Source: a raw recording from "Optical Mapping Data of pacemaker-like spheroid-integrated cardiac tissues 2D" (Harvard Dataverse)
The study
Engineered neonatal rat ventricular cardiomyocyte tissues (sink) were joined to pacemaker-like spheroids (source) and imaged by calcium optical mapping. A companion 2D set compares source/sink pairings; this file is from the 3D set, two samples each recorded four times in succession.

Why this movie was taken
It is the third recording of sample S4_20u, begun about 96 s after the first, so a repeat of one tissue. Genetic modification, treatment and the meaning of "20u" are unrecorded. The tissue is a rectangular frame with three openings and a neck and tab at right; that the spheroid sits there is inferred. Left: raw fluorescence (gamma 0.8). Right: dF/F of the same field, black 0 to white 0.22, brighter meaning higher calcium. Indicator and pixel size are unknown. 400 frames, 10 ms apart, each averaging two camera frames, cover 15 to 19 s of a 30 s recording at 200 Hz. No stimulus is recorded; the tissue is inferred to be unpaced. The view is cropped. dF/F uses slight smoothing and a running 3 s baseline, without camera-offset subtraction or motion correction, so movement can alter edges; glow outside the tissue is probably scattered light.

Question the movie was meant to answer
Does calcium change in the tissue during this excerpt, and if so where, when and in what spatial pattern?

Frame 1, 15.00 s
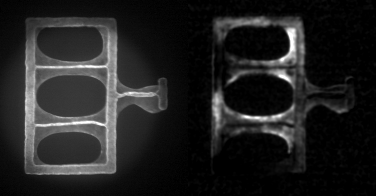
This tissue is an engineered 3D construct of neonatal rat ventricular cardiomyocytes, a frame around three openings with two crossbars, thin webs lining the openings, and a neck and tab where the pacemaker-like spheroid probably sits. In cardiomyocytes generally, an action potential opens L-type calcium channels, the entering calcium triggers ryanodine receptors to release much more from the sarcoplasmic reticulum, and SERCA and the sodium-calcium exchanger then clear it. Gap junctions pass the depolarisation on, so a beat travels as a calcium wave. The spheroid is a small source that must supply enough current through the narrow neck to excite a much larger sink, and the recording asks whether, where and in what order calcium rises without apparent pacing.

The excerpt opens with the tissue already active and out of step with itself. Calcium is high beside the upper opening on the neck-side limb, along both crossbar margins facing the middle opening, and partway down the far limb. It is low along the bottom bar and upper far limb, and only modest in the neck and tab. Low regions could be awaiting activation or already recovered, so one frame cannot give the wave's direction or origin. The brightest rims are thin webs with low resting fluorescence, which exaggerates their relative rise, so brightness does not rank calcium between thick and thin tissue.

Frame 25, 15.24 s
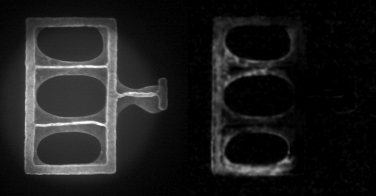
The calcium wave is still moving through the frame, finishing with the bottom bar while the tissue nearer the neck recovers. Cells of the far limb, dark along its upper part and low end at the start, fill within about 40 to 80 ms. The front then turns the far bottom corner and crosses the bottom bar toward the neck side, reaching that corner by 15.24 s. The low far limb and bottom bar were therefore awaiting activation, not recovering.

Behind the front, calcium falls more slowly, probably through SERCA and sodium-calcium exchange. The neck, tab and neck-side limb return nearly to baseline first, and the far limb and bottom bar stay raised, consistent with activation spreading from the neck side, though its start was not recorded.

The lower neck-side limb is already fading at 15.00 s, right down to the bottom corner, so it fired before the excerpt began. On the opening's margin just above that corner, a brighter signal sits without advancing, and the bar is excited from the far side instead. Local block, weak coupling or cells still refractory from that earlier firing could all explain this. If the limb has regained excitability, the arriving wave could enter it; no re-entry is visible yet.

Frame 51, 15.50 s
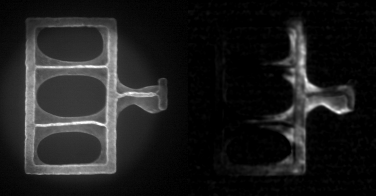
The tissue starts a second beat before the first has finished. Around 15.28 s, calcium rises along one margin of the neck, first partway along it and then brightest where it joins the frame by 15.33 s. No visible wave connects this site to the bottom corner, so it is probably a separate focus, though a small re-entrant circuit or hidden pathway in the neck remains possible. The tab lights only later, at about 15.41 to 15.46 s, so the beat does not visibly begin at its outer end, where the spheroid might sit.

Meanwhile the old wave creeps around the bottom corner and re-enters the recovered neck-side limb. The turn takes about 130 ms, whereas the longer climb from there to the lower crossbar takes only about 75 ms, so weak coupling or incomplete recovery probably slows conduction in the corner itself. The old wave probably also fires the thin web beside the bottom opening, which lights just after the limb next to it.

The two fronts close on each other near the lower crossbar by 15.50 s, and should extinguish there because each meets refractory cells. Both crossbars are now being invaded from the limb, while the far limb has nearly returned to baseline and is probably excitable again.

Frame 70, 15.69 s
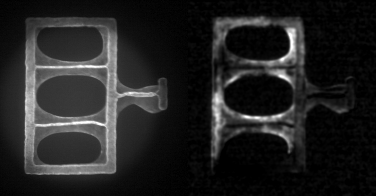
The second beat crosses the frame along three parallel paths, and the old wave appears to have died where the two fronts met: no separate front leaves the lower neck-side limb as the bottom bar returns to baseline. The lower crossbar conducts fastest, carrying calcium to its far end by about 15.56 to 15.60 s. The upper crossbar and top bar arrive some tens of milliseconds later.

The far limb then fires first at the lower crossbar, around 15.63 s, after a short lag. A thin strand probably has to charge a larger mass of cells there, a source-sink mismatch. Calcium spreads both ways along the limb, joined by the top-bar front, and now heads toward the dark, recovered bottom bar. Roughly the same stage was seen at 15.00 s, suggesting a repeating route about 0.7 s apart.

Neck and tab have nearly recovered. On the neck-side limb, signal creeps along the bottom opening's margin but stops short of the corner. Its neighbours below were fired by the old wave only about 0.3 to 0.4 s earlier and the limb beside it still holds calcium, so incomplete recovery could stop it as readily as a local block.

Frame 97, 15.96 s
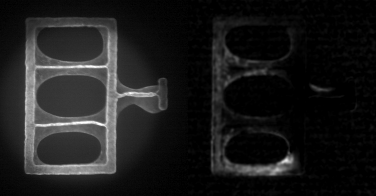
The second beat finishes in the bottom bar while a third begins in the neck. From the far limb, the calcium wave turns the bottom corner at about 15.74 s, crosses the bar in roughly 180 ms and reaches the neck-side corner by 15.92 s. Elsewhere cells clear calcium in the order they fired: neck and neck-side limb first, then crossbars, with the far limb still slightly raised.

Signal on the neck-side limb's inner margin stays at one point just above the corner and fades there until the bar's wave arrives from the other side. It had reached that point while neighbouring cells were still recovering from the old wave, so its failure to cross does not show a fixed one-way block.

The neck margin brightens faintly at 15.92 s and clearly by 15.96 s, about 0.67 s after its previous onset. The corner and limb between are not visibly bridged, so a spontaneous focus remains likeliest. The neck again fires just as the bar finishes, but one regular source driving a fixed route would also produce that timing, so it does not prove re-entry.

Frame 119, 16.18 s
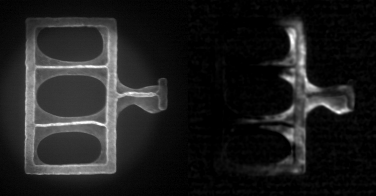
The neck starts the third beat slowly, then captures the frame quickly. For about 100 ms after onset, calcium builds mostly along one neck margin, peaking at its root. Only around 16.03 s does the other half of the neck begin to light, and by 16.07 s the adjoining limb fires. That delay fits a small source struggling to charge a larger sink, though slow conduction across the neck's central ridge could contribute. The tab again follows, by 16.07 to 16.11 s, so it does not visibly lead.

Once captured, the neck-side limb carries calcium both ways, reaching the top corner and both crossbars by 16.18 s. The old wave turns the bottom corner and climbs the lower limb; a dim gap near the lower crossbar at 16.11 s closes by 16.14 s, where the fronts probably extinguish each other.

The neck fired while the limb between was still dark, favouring a separate focus over re-entry along this visible route. The sequence and its timing closely repeat the previous beat, and the far limb has recovered.

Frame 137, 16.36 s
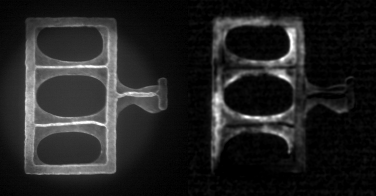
The third beat repeats the crossing of the second, with the far limb again the bottleneck. The lower crossbar carries calcium to its far end by about 16.24 s, yet the limb there lights only faintly at 16.27 s and clearly by 16.30 s. That is about 0.67 s after its previous firing, matching the neck's interval.

The upper crossbar shows the mismatch more strongly. Calcium reaches its far end by about 16.27 to 16.30 s, but the limb opposite is still dark at 16.33 s and fills as fronts from the lower crossbar and the top corner close in. The thin strand probably supplies too little current to fire that mass of cells promptly, though the arriving fronts hide whether it would eventually have succeeded.

By 16.36 s the far limb's wave nears the bottom corner, and the bottom bar has recovered. Neck and tab are almost at baseline. Signal along the bottom opening's neck-side margin again stops above the corner, beside cells that the old wave fired shortly before, so incomplete recovery or weak coupling could hold it there.

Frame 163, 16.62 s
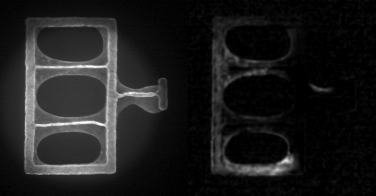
The third beat ends in the bottom bar as the neck starts a fourth. From the far limb, the calcium wave turns the bottom corner by 16.40 s, crosses the bar and reaches the neck-side corner by about 16.58 s, again taking roughly 180 ms. Behind it, cells recover in firing order: neck and neck-side limb reach baseline, while the far limb still holds some calcium.

The neck margin brightens faintly at 16.58 s and clearly by 16.62 s, again about 0.66 s after its last onset. The limb between it and the corner is dark, so a steady focus remains likeliest, though a hidden pathway is not excluded.

On the bottom opening's neck-side margin, signal does not advance; it fades in place until the bar's wave arrives. The old wave had just climbed this limb, so refractory cells left by that passage could stop the new signal without a fixed defect at the corner.

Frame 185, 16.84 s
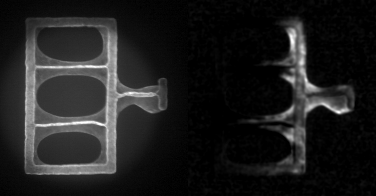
The neck repeats its slow build-up and rapid capture of the frame for the fourth beat. Calcium first appears partway along one neck margin and moves to the root by 16.66 to 16.69 s, so this beat seems to start within the neck web, not at the junction with the frame. Only by 16.69 s do cells beyond the central ridge begin to rise, and the limb fires by 16.73 s, again over 100 ms after onset. A few early cells probably lose much of their current to resting neighbours until enough are recruited to excite the limb. The outer tab lights later, by 16.77 s.

The limb then carries calcium to the top corner within about 110 ms and into both crossbars, the lower one again leading. The old wave climbs from the bottom corner and meets the new front near the lower crossbar by 16.77 to 16.80 s, where both probably extinguish. The neck lit while the limb between was dark, again favouring a separate focus, though hidden conduction remains possible.

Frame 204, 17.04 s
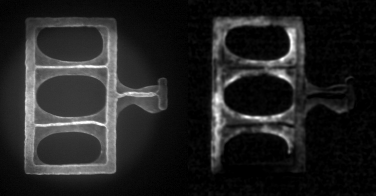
The fourth beat crosses to the far limb along the same route as before, with no obvious beat-to-beat alternation. The lower crossbar carries calcium to its far end by 16.90 s, and the limb there lights faintly by 16.94 s and clearly by 16.97 s, about 0.67 s after its last firing.

The upper crossbar shows why it is slower. Calcium on its middle-opening margin barely advances from 16.84 to 16.90 s, while a thin signal runs ahead on the other side of its central ridge. By 16.94 s both sides are raised to the far end, so the lagging side was probably excited partly across the ridge. The limb opposite stays dark through 17.01 s, filling by 17.04 s as fronts arrive from the lower crossbar and top corner, again consistent with source-sink mismatch.

Neck and tab are almost recovered. The wave nears the bottom far corner, while signal on the bottom opening's neck-side margin again stops above its corner; refractory cells or local block could explain that.

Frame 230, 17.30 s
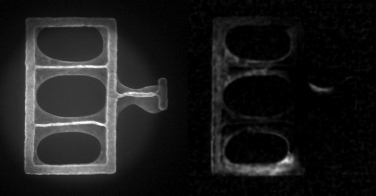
The fourth beat ends in the bottom bar just as the neck starts a fifth. Calcium turns the far bottom corner by 17.08 s and reaches the neck-side corner by 17.26 s, again about 180 ms. There the wave slows: at 17.30 s the brightest cells still hug the opening's corner and have only begun to climb the limb, suggesting weak coupling or cells not yet fully recovered. The margin signal above that corner stays nearly in place until this wave arrives.

The neck lights faintly at 17.26 s, midway along the same margin, and by 17.30 s the signal extends toward the root. Limb and tab are dark, so this beat too seems to start within the neck web, probably at a focus, though a hidden pathway remains possible. The other half of the neck, which fires late, was the last part to fade, at about 17.21 s. The interval is about 0.66 s, as in the earlier beats, so the focus keeps a steady rate.

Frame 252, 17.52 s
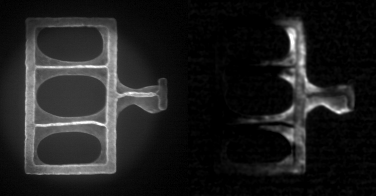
The neck starts the fifth beat by the same slow build-up, and captures the neck-side limb about 100 to 150 ms after its first signal. Calcium gathers at the neck root through 17.34 s, and the half beyond the ridge rises clearly only by 17.37 s. The adjoining limb fires by 17.41 s, with the outer tab following at 17.41 to 17.45 s. The limb then conducts quickly, reaching the top corner by 17.52 s.

The old wave lingers at the bottom corner until about 17.37 s, then climbs the lower limb to the crossbar within about 80 ms. That hesitation suggests the corner cells must charge a larger or incompletely recovered mass before it fires. The fronts meet near the lower crossbar at about 17.45 to 17.48 s and probably extinguish.

In the upper crossbar, calcium enters the upper-opening side by 17.45 s, but the middle-opening side lags until 17.52 s. Its midportion was still shedding the previous beat's calcium at 17.41 to 17.45 s, so late recovery may add to its slow conduction.

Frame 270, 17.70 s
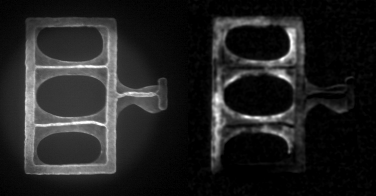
The fifth beat crosses the frame by the same route, and the far limb again delays it. The lower crossbar carries calcium to its far end by 17.55 to 17.58 s, but the limb there rises only faintly at 17.61 s and clearly at 17.64 s, about 0.67 s after its last firing.

In the upper crossbar, the middle-opening side stalls near the neck-side limb until 17.58 s while a thin signal advances beyond the ridge. By 17.61 s the stalled side is raised almost to its far end, too abruptly for its earlier pace, which strengthens the case for excitation across the ridge. The limb opposite stays mostly dark until fronts from the lower crossbar and top corner converge by 17.70 s, again consistent with source-sink mismatch.

A thin line along the far limb's outer edge precedes its firing and is probably tissue pulled by contraction elsewhere. The bottom bar has recovered as the front approaches, and signal on its opening's neck-side margin again ends above the corner.

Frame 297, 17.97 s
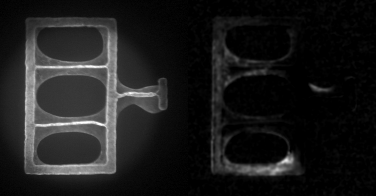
The fifth beat ends in the bottom bar as the neck starts a sixth. From the far limb, the calcium wave turns the bottom corner by 17.75 s and reaches the neck-side corner by 17.93 s, the same roughly 180 ms as before. Cells beside the opening brighten there first, and by 17.97 s calcium has spread outward in the corner but barely up the limb, again suggesting a slow, weakly driven turn.

The neck lights faintly midway along its margin at 17.93 s and brightly toward the root by 17.97 s, about 0.67 s after its last onset. Limb and tab are quiet, so a steady focus within the neck web remains likeliest, though a hidden pathway is not excluded.

The bright end of the margin signal above the corner coincides with a small speck in the raw fluorescence, so slight movement of that speck may contribute, and it need not mark the exact point where conduction stops.

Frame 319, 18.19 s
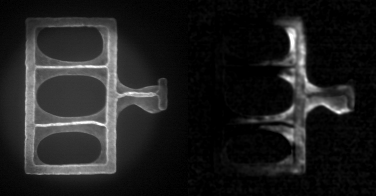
The neck builds its sixth beat slowly, then captures the frame about 0.67 s after the fifth. Calcium intensifies at the neck root by 18.01 s. Cells beyond the central ridge then rise together along much of its length by 18.04 s, so excitation probably crosses the ridge on a broad front rather than only around the root. The limb fires by 18.08 s, the outer tab brightens mainly by 18.12 s, and the limb carries calcium to the top corner by 18.19 s.

The old wave barely leaves the bottom corner until 18.04 s, then climbs the lower limb and meets the new front near the lower crossbar by about 18.12 s, where both probably extinguish. The neck had already lit with dark limb between them, again favouring a separate focus.

On the upper crossbar's middle-opening side, small patches beside the limb light by 18.08 s but advance little until 18.19 s. The previous beat's calcium lingers farther along at 18.08 s, consistent with late recovery or weak drive.

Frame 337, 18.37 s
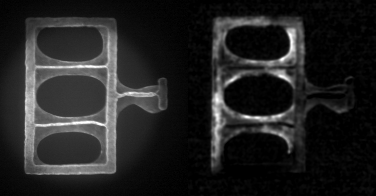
The sixth beat crosses the frame by the established route, again pausing where thin crossbars must excite the far limb. The lower crossbar carries calcium to its far end by 18.22 to 18.25 s, and the limb there rises faintly at 18.28 s and clearly by 18.31 s, about 0.67 s after its last firing.

In the upper crossbar, the middle-opening side stays stalled beside the neck-side limb through 18.25 s while a thin signal runs ahead beyond the ridge. By 18.28 s it is raised dimly to its far end, a repeat that again favours excitation across the ridge. The limb opposite remains dark at 18.34 s and fills by 18.37 s, as fronts from the lower crossbar and top corner converge. Source-sink mismatch probably delays both junctions; weaker drive from the upper crossbar could explain its longer lag.

Neck and tab approach baseline, and the bottom bar is quiet as the far limb's front nears its corner.

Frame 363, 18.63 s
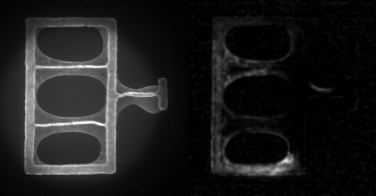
The sixth beat ends in the bottom bar while the neck starts a seventh. From the far limb, the calcium wave turns the bottom corner by 18.41 s and reaches the neck-side corner by about 18.59 s, the familiar 180 ms or so. There it nearly stalls: by 18.63 s the cells beside the opening have brightened and joined the margin signal above, but the limb is not yet climbing, again suggesting weak drive into it. That margin signal had only faded in place.

Cells elsewhere clear calcium largely in firing order. The lower crossbar is almost at baseline by 18.59 s, while the middle-opening side of the upper crossbar, which fired later, still holds some at 18.63 s. That leaves it less time to recover before the next wave, consistent with its repeated stall.

The neck margin lights clearly by 18.63 s, about 0.66 s after its last onset, with limb and tab quiet. A regular focus in the neck remains likeliest, though a hidden pathway is not excluded.

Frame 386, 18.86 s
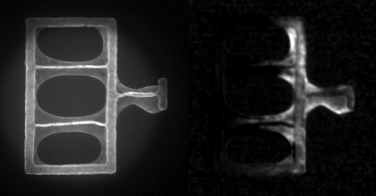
The neck builds its seventh beat slowly and captures the neck-side limb again about 0.67 s after the sixth. Calcium gathers toward the root by 18.67 s, cells beyond the central ridge rise along a broad stretch by 18.71 s, and the limb fires by 18.75 s. The outer tab brightens mainly by 18.78 s, so it still does not visibly lead.

The limb then conducts quickly, reaching the top corner by about 18.82 s. Its thin margin beside the upper opening fills strongly only by 18.86 s, suggesting that excitation crosses more slowly from the limb into the thin web, as it does across the neck ridge.

The old wave leaves the bottom corner after 18.71 s and meets the new front near the lower crossbar by about 18.82 s, where both probably extinguish. On the upper crossbar's middle-opening side, patches lit by 18.75 s barely spread until 18.86 s, repeating the stall while the lower crossbar leads.

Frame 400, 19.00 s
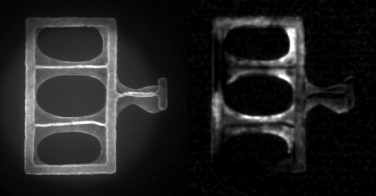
The seventh beat crosses the frame by the same route, and the far limb again delays it. The lower crossbar carries calcium to its far end by 18.91 s, but the limb there rises faintly at 18.95 s and clearly by 18.98 s, about 0.67 s after its last firing. The limb opposite the upper crossbar is still dark at 19.00 s, with fronts approaching from the lower crossbar and top corner, again consistent with source-sink mismatch.

On the upper crossbar's middle-opening side, cells beside the limb stay stalled. At 18.93 s a dim strip appears along the ridge, beyond that patch, and calcium then spreads toward the opening by 19.00 s. That order is the clearest support yet for excitation crossing the ridge from the faster side.

Neck and tab are recovering. The excerpt thus ends near its opening stage, after about six cycles in 4 s: a stable rhythm, probably from a focus in the neck, though hidden re-entry remains possible.

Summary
This engineered 3D tissue of cardiomyocytes beats without a recorded stimulus, passing each beat cell to cell, probably through gap junctions, as a calcium wave. The first wave is already under way at 15.00 s. Six further beats begin in the neck, near 15.28, 15.94, 16.60, 17.26, 17.93 and 18.60 s, 0.66 to 0.67 s apart (1.5 Hz).

In each, calcium appears partway along one neck margin and builds for 100 to 150 ms before the adjoining limb fires. The tab generally follows the neck. The wave then spreads along the neck-side limb, crosses the crossbars and top bar (lower crossbar first), pauses before the far limb, turns the far bottom corner and crosses the bottom bar in about 180 ms. It slows severalfold at the neck-side corner, climbs the lower limb and meets the next beat's front near the lower crossbar, where both probably extinguish. Cells clear calcium largely in firing order, probably by SERCA and sodium-calcium exchange. The rhythm and route stay stable to 19.00 s.

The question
Yes: the movie clearly shows that calcium changes, where and in what order. Almost the whole tissue participates in every beat, as a travelling wave rather than a simultaneous rise. At 16.18 and 18.19 s, the neck, tab and neck-side limb are high while the far limb is dark; at 15.00, 17.04 and 19.00 s, the crossbars and far limb are raised while the neck recovers and the bottom bar is low. The close match at 15.00 and 19.00 s, six cycles apart, shows the repetition.

The origin is answered only partly. The earliest visible signal is within the neck, but the spheroid's position is inferred and its role unproven; in related cultures, unmodified ventricular cells also started spontaneous waves (PMC6864514). One repeat also cannot show a treatment effect.

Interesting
First, the neck starts each beat just as the old wave reaches the neck-side bottom corner, so some tissue is always active. A regular focus probably explains this (moderate to high confidence). The limb between is dark, and across four recordings of this tissue the wave takes a steady 0.60 to 0.62 s from neck to corner, although the interval varies from about 0.65 to 0.70 s. In the first recording, one wave crossed the bottom opening's neck-side margin and fired the corner about 85 ms early without bringing the neck's next beat forward. That crossing also shows that the margin, where signal stops in every beat here, is not permanently blocked. A hidden circuit within the neck would look similar. Cutting the bottom bar should leave a focus beating but stop a circuit through the bar; voltage mapping would help.

Second, the neck's slow build-up and the far limb's delays suggest small sources struggling to charge larger sinks, as conduction is least secure where few cells must excite many (PMC4244803) (moderate to high confidence for the delays, moderate for the cause). Varying strand width, or partly blocking gap junctions, should change these delays and might cause block.

Third, the upper crossbar's middle-opening side stalls beside the limb, then fires along much of its length within about 30 ms, far faster than its earlier pace and seemingly from across its ridge (moderate to high confidence; late recovery could contribute, while movement is too small to explain it). The ridge may separate strands that are only weakly coupled. Voltage mapping, connexin-43 staining, or cutting along the ridge could test this.

